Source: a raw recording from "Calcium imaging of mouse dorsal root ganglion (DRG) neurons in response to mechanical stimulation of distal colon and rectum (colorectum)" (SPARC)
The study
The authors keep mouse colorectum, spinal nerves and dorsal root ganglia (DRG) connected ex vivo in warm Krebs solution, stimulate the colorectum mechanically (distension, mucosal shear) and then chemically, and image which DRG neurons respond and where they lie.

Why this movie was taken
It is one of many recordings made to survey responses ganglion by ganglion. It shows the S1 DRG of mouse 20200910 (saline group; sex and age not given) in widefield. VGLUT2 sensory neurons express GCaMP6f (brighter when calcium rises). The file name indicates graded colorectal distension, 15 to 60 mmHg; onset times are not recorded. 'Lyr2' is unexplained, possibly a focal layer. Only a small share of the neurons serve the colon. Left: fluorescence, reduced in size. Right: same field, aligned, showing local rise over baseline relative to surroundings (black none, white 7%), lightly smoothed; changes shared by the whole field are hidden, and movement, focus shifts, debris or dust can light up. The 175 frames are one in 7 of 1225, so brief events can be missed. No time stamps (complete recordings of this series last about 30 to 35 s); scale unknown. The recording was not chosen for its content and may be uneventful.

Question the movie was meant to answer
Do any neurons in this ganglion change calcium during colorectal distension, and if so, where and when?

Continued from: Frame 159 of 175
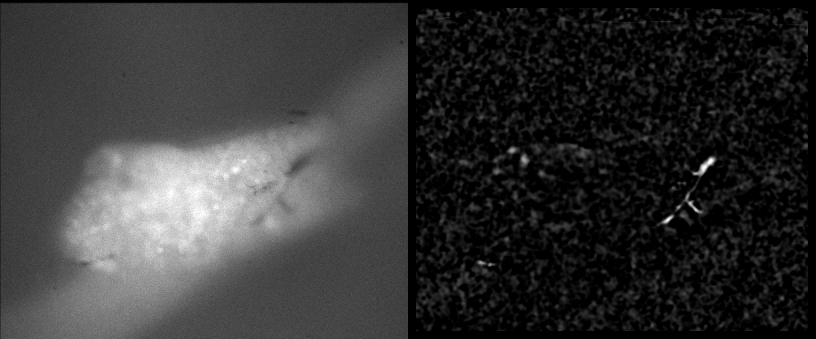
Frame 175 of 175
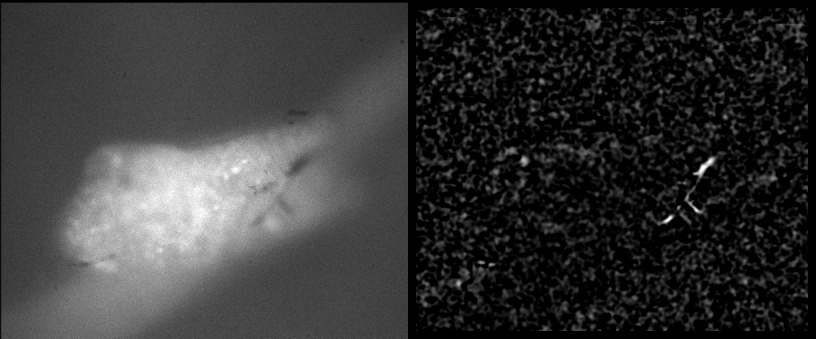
The ganglion stays in its resting position to the end, about 8 s in all, and no sensory neuron shows a convincing new calcium transient. The pressure series is probably over. The two lobe bodies stay nearly level with the branched dark structure, as cells in focus at rest would. In the last frame the outer body and the edge arc fade, but noise rises across the whole field, so this is not evidence of calcium clearance, and the scattered specks are not new responders.

Overall, one neuron in the lower middle very probably produced two brief calcium transients about 22 s apart. If the four pulls mark the pressure steps, the first began about 0.7 s before the 15 mmHg step and the second late in the 60 mmHg step. It missed the onsets at 30, 45 and 60 mmHg, so it does not behave like a muscular afferent that codes distension, and spontaneous firing is the simpler reading. No population response is visible, though brief, deep or movement-masked firing could have been missed.

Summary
The S1 ganglion holds sensory cell bodies, a few of which serve the colorectum. Stretch makes mechanosensitive endings fire, and spikes reaching the soma admit calcium, brightening GCaMP6f. Times assume a 30 to 35 s recording.

The ganglion was pulled from its resting position four times, near 1.5, 7.5, 13.5 and 19.5 s. Each pull was held for 4 to 5 s, was larger than the last (about one and a half to three soma widths), and was followed by a return. These are very probably the four pressure steps: published recordings from such a preparation used 5 s steps of 15, 30, 45 and 60 mmHg (PMC6513768). A second distension recording of this ganglion shows the same pulls at nearly the same frames, an L5 distension recording shows smaller ones at similar times, and an L1 mucosal shear recording shows none.

One neuron in the lower middle showed a calcium rise at about 0.7 s that ended by about 2.2 s, and another at about 23 s that ended by about 25 s. Both fit short bursts followed by calcium clearance. Most other signals followed the movement. Two bodies in the blunt lobe and the branched line were bright at rest; another lobe spot, the edge arc and a crescent were bright during each pull. No population response appeared.

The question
One neuron changed calcium, at frames 4 to 11 and 125 to 135. Distension probably caused neither event. The first began about 0.7 s before the first pull, and the second began 3.5 to 4 s into the fourth and outlasted its release. The neuron was silent at the second, third and fourth onsets, whereas low-threshold muscular afferents should answer every step and high-threshold ones 30 mmHg and above. Spontaneous firing is simpler, but the pressure was not recorded and a delayed or irregular response is not excluded.

The lobe spot brightened in all four holds and more with each, as a slowly adapting afferent would. It rose and fell on the same course as the arc and crescent, so refocusing explains it better. Frames 1, 34 and 175 show the resting pattern, 73 the third pull starting, and 108 the fourth hold. Brief, deep, field-wide or movement-masked responses could have been missed.

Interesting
1. The ganglion itself probably reports the stimulus, moving further with each pressure step. I am confident that the pulls follow the distension, because they recur at the same frames in other recordings; the route, perhaps tension in the nerve, is a guess. Logging valve and pressure signals with the images would test it.

2. Two similar transients came about 22 s apart in what is very probably one neuron, and neither was locked to a step onset. I favour spontaneous bursting, with moderate confidence. Repeating the series, recording without distension, and tracing from the colon would test this. In the other recording of this ganglion I found no comparable transient, though this cell may have been out of focus there.

3. The dark branched structure sharpens during the pulls here but blurs during them in the other recording, so distension probably moves the ganglion in depth as well as sideways. It could be a vessel, pigment cells on the capsule, or debris; my confidence is low. A focal stack, vessel labelling and histology would identify it.

